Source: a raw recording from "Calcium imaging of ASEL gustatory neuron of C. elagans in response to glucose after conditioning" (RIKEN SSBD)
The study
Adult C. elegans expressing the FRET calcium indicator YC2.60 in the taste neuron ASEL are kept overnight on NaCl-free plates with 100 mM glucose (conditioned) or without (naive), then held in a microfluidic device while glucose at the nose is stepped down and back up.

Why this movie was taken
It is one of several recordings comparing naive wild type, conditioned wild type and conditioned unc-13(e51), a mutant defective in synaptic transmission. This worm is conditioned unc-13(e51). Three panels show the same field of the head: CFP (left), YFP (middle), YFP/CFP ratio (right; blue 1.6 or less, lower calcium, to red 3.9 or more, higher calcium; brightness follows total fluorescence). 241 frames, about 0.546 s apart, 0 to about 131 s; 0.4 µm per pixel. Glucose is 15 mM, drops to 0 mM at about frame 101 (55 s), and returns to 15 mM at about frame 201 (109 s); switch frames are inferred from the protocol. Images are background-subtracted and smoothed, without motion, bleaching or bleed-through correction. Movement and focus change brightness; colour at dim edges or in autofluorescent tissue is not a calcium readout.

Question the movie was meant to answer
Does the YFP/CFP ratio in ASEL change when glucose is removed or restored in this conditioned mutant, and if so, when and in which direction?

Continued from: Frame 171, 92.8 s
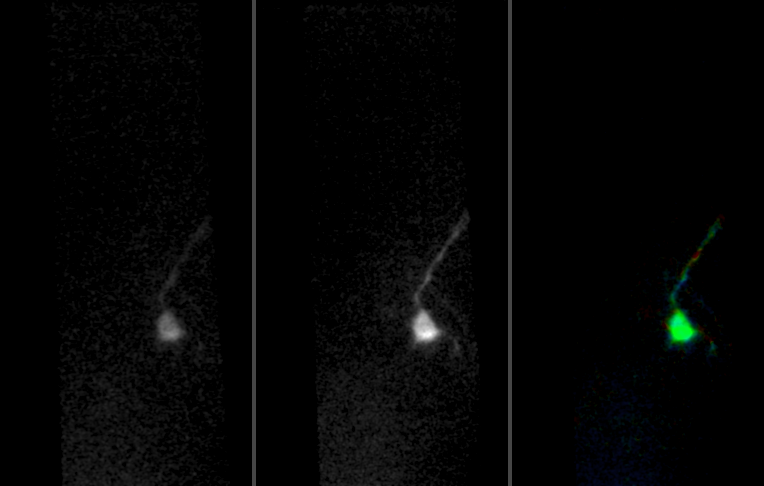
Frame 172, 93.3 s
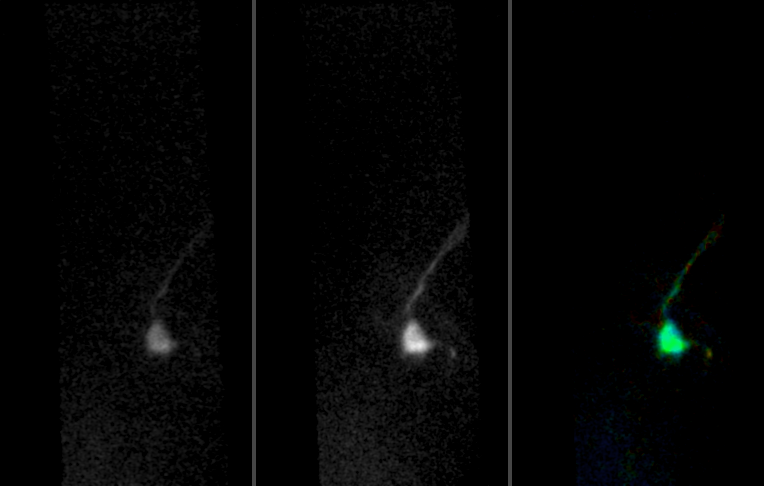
ASEL is back at rest about 38 s after glucose removal, with the third pulse over and no new one starting. Most of the soma now reads about 2.5, against about 2.6 at 92.8 s. So small a step is within the usual flicker, though it fits the last of the calcium being pumped out and slow release from YC2.60.

The head moves instead, continuing a withdrawal that began about 1 s earlier: it carries the soma nearly half its length back from the nose and pulls the dendrite straighter near the cell body. The slight ratio differences across the soma are therefore probably CFP and YFP mismatch, and the high spot on the probable axon's hook is too weak in CFP to show local calcium entry. A withdrawal also followed the first pulse, but there it started about 1 s after the peak, whereas this one starts more than 4 s after the third pulse's peak and the second had none, so nothing here links ASEL activity to the movement.

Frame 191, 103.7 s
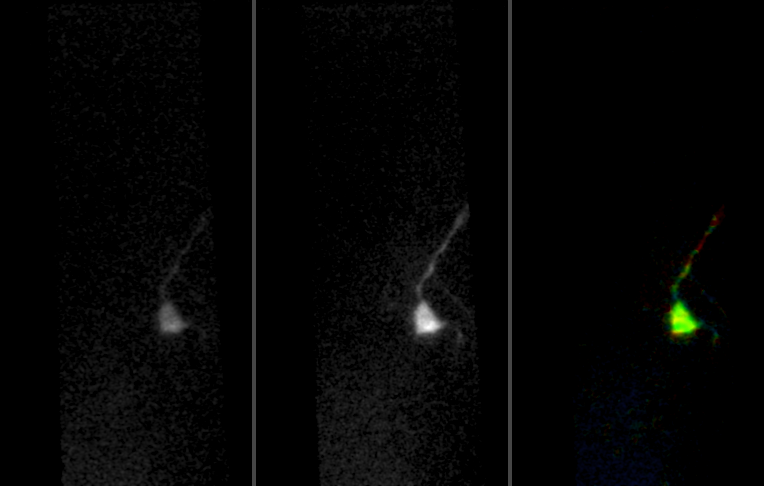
ASEL fires a fourth calcium pulse about 45 s after glucose removal, before glucose is due back. It first clears further: the soma ratio falls from about 2.5 at 93.3 s to about 2.3 at 96.6 s, so the third pulse's tail was not quite over at 93.3 s. It edges up to about 2.5 by 98.2 s, steps to 3.2 at 99.9 s and peaks near 3.6 at 101.0 s, then declines through 3.3 to about 3.0 at 103.7 s.

The whole soma takes part and CFP dims while YFP brightens, so real calcium entry explains this better than the modest noseward drift.

The fast rise and slower fall suggest brief channel opening followed by clearance and slow YC2.60 release. Low ratios also followed the second pulse, which is consistent with reduced entry after a pulse, perhaps from hyperpolarization. Peaks roughly 12 to 19 s apart, each starting within about a second, suggest irregular bursting in an excitable ASEL, though uneven flow or peptide input remains possible.

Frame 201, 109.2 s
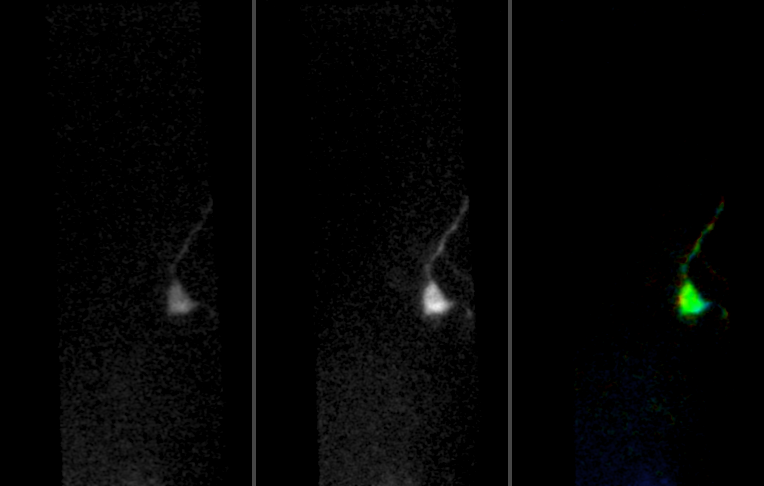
ASEL ends its fourth calcium pulse and is at rest as glucose is due to return. The soma ratio falls from about 3.0 at 103.7 s to about 2.7 at 105.3 s, then holds between about 2.6 and 2.8 through 109.2 s. Pumps and exchangers have probably cleared most of the load, with calcium entry again matched by removal, at a level slightly above the 2.5 just before this pulse.

No dip to about 2.2 or 2.3 follows, although about 8 s have passed since the peak, about when the lows after the second and third pulses came. This weakens the 103.7 s argument that reduced entry, perhaps from hyperpolarization, regularly follows a pulse.

The head creeps noseward, so the flank-to-flank split at 109.2 s, lower toward the probable axon, is best explained by CFP and YFP mismatch.

A steady resting level makes a fair starting point for glucose return. With peaks 12 to 19 s apart, however, another pulse would be due by chance within the next several seconds, so a single rise then would be weak evidence of a response to restoration.

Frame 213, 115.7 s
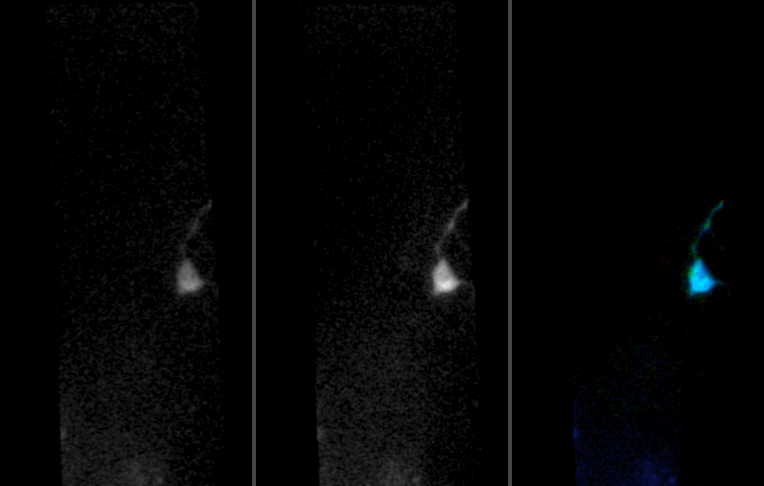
ASEL probably lowers its calcium in response to glucose return. The soma ratio leaves about 2.7 at the inferred switch and falls steadily, through about 2.4 at 111.3 to 112.4 s and 2.2 at 114 s, to about 2.1 at 115.7 s. This is below the 2.2 lows at 49.1 and 77.5 s and the lowest soma reading so far. CFP brightens by nearly a fifth while YFP dims by about a tenth, the whole soma takes part and the dendrite's ratio falls too, so calcium loss is the best reading. The soma's noseward drift largely stops by 113 s while the ratio keeps falling, and poorer focus would dim both signals rather than move them in opposite directions.

Glucose probably reduces depolarization and calcium channel opening, so pumps and exchangers win; slow YC2.60 release could stretch the fall. That mirrors the rise on removal. However, lows near 2.2 also occurred without glucose, so a late post-pulse dip remains possible. Suppression would be better supported if the low level persists and pulses stay absent.

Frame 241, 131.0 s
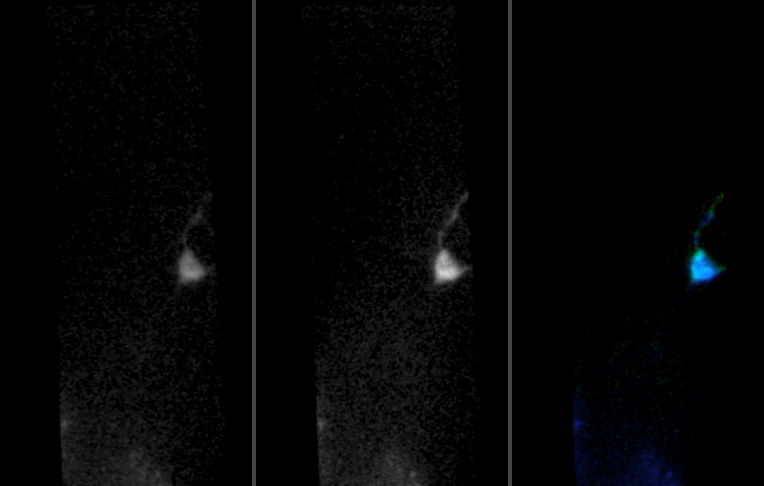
ASEL keeps its calcium low for the rest of the recording, about 22 s into restored glucose, and fires no further pulse. The soma ratio eases from about 2.1 at 115.7 s to about 1.9 by 120.6 s. It then wavers between about 1.8 and 2.0, ending near 2.0 with a slightly higher flank, probably CFP and YFP mismatch.

This outlasts the brief dip at 77.5 s, and the 30 s since the last peak exceeds the earlier 12 to 19 s intervals. Both strengthen the case at 115.7 s for suppression over a late post-pulse dip. Glucose probably hyperpolarizes ASEL or closes its calcium channels, leaving pumps and exchangers dominant.

Calcium sits below the 2.2 to 2.9 seen in the same glucose before removal, so ASEL may respond to the increase itself and adapt slowly. YFP bleaching is unlikely to account for it: the lows at 49.1, 77.5 and 96.6 s were all about 2.2 to 2.3, with no downward trend. In this one unc-13 worm, removal raises ASEL calcium within a second and is followed by repeated pulses, whereas restoration is followed by a fall, consistent with sensing that does not need normal fast synaptic input.

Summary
ASEL is a taste neuron with a sensory ending at the nose. When it depolarizes, calcium probably enters through voltage-gated channels and is then cleared by pumps and exchangers; YC2.60 reports this as a rise and fall in YFP/CFP ratio, slowed by its tight calcium binding. In 15 mM glucose, ASEL's soma wandered between about 2.2 and 2.9 without large pulses. Within a second of the inferred removal near 55 s the ratio left this range, climbing from about 2.6 to a peak near 4.3 at 56.8 s as CFP dimmed. ASEL returned to its resting range by 61.7 s, although glucose was still absent. Three more pulses peaked near 69.3 s (3.4), 87.9 s (3.8) and 101.0 s (3.6), with rest or brief dips to about 2.2 to 2.3 between them. After the inferred glucose return near 109 s, the ratio fell from about 2.7 to 2.1 by 115.7 s and stayed near 1.8 to 2.0 until 131.0 s, without another pulse.

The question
Yes: ASEL's ratio rises on glucose removal and falls on restoration. The rise is clear: from 54.6 to 56.8 s the whole soma leaves its resting range, with reciprocal CFP and YFP changes. The fall, from 109.2 to about 120.6 s and held to 131.0 s, is less sharp, because lows near 2.2 also occurred before removal (49.1 s) and without glucose (77.5 s). Five other recordings of this dataset (three conditioned unc-13, one conditioned and one naive wild type) support both: all rise after removal, four of them at the same frame as here, and all are lower after glucose returns, although one unc-13 worm began falling about 5 s before the inferred switch. Bleaching is an unlikely cause of the fall, since earlier lows show no downward trend. Switch times are still inferred, and each worm gets one step each way. The response fits sensing without normal fast synaptic input, but does not exclude peptides or osmotic effects. Because the naive wild type also rises on removal, the rise need not depend on conditioning; these few worms do not show what conditioning changed.

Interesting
1. ASEL pulses repeatedly without glucose (69.3, 87.9, 101.0 s). Glucose absence may make the neuron excitable enough to burst, perhaps through the EGL-19-dependent all-or-none depolarization that salt evokes in ASEL [PMC6401061]. The pulses are convincing, but separate pulses are not the rule: one other unc-13 worm fluctuates strongly, while the remaining four recordings stay raised for most of the glucose-free period. Longer recordings with sham switches and a flow dye would test the link to glucose, and blocking peptide release (unc-31) in this mutant would test residual peptide input.

2. ASEL settles at about 1.8 to 2.0 in restored glucose, below its earlier 2.2 to 2.9 in the same concentration. It may respond to the increase and adapt slowly, or be recovering from repeated pulses. One other unc-13 worm and the conditioned wild type also end below their starting range on average, but the other three end near it. Confidence is fairly high for a calcium drop, low for the cause. Several minutes of restored glucose, plus voltage recording, would help.

3. The head withdraws from 57.9 s, about 3 s after the first rise began, despite impaired synaptic transmission. Residual motor output or a pressure change could explain it; no such large withdrawal follows the switch within 5 s in the other recordings, which makes a pressure change at the switch less likely. Confidence in any link to ASEL is low, because the second and fourth pulses had no withdrawal and a smaller one came more than 4 s after the third peak. Sham switches and optogenetic ASEL activation in unc-13 would test it.

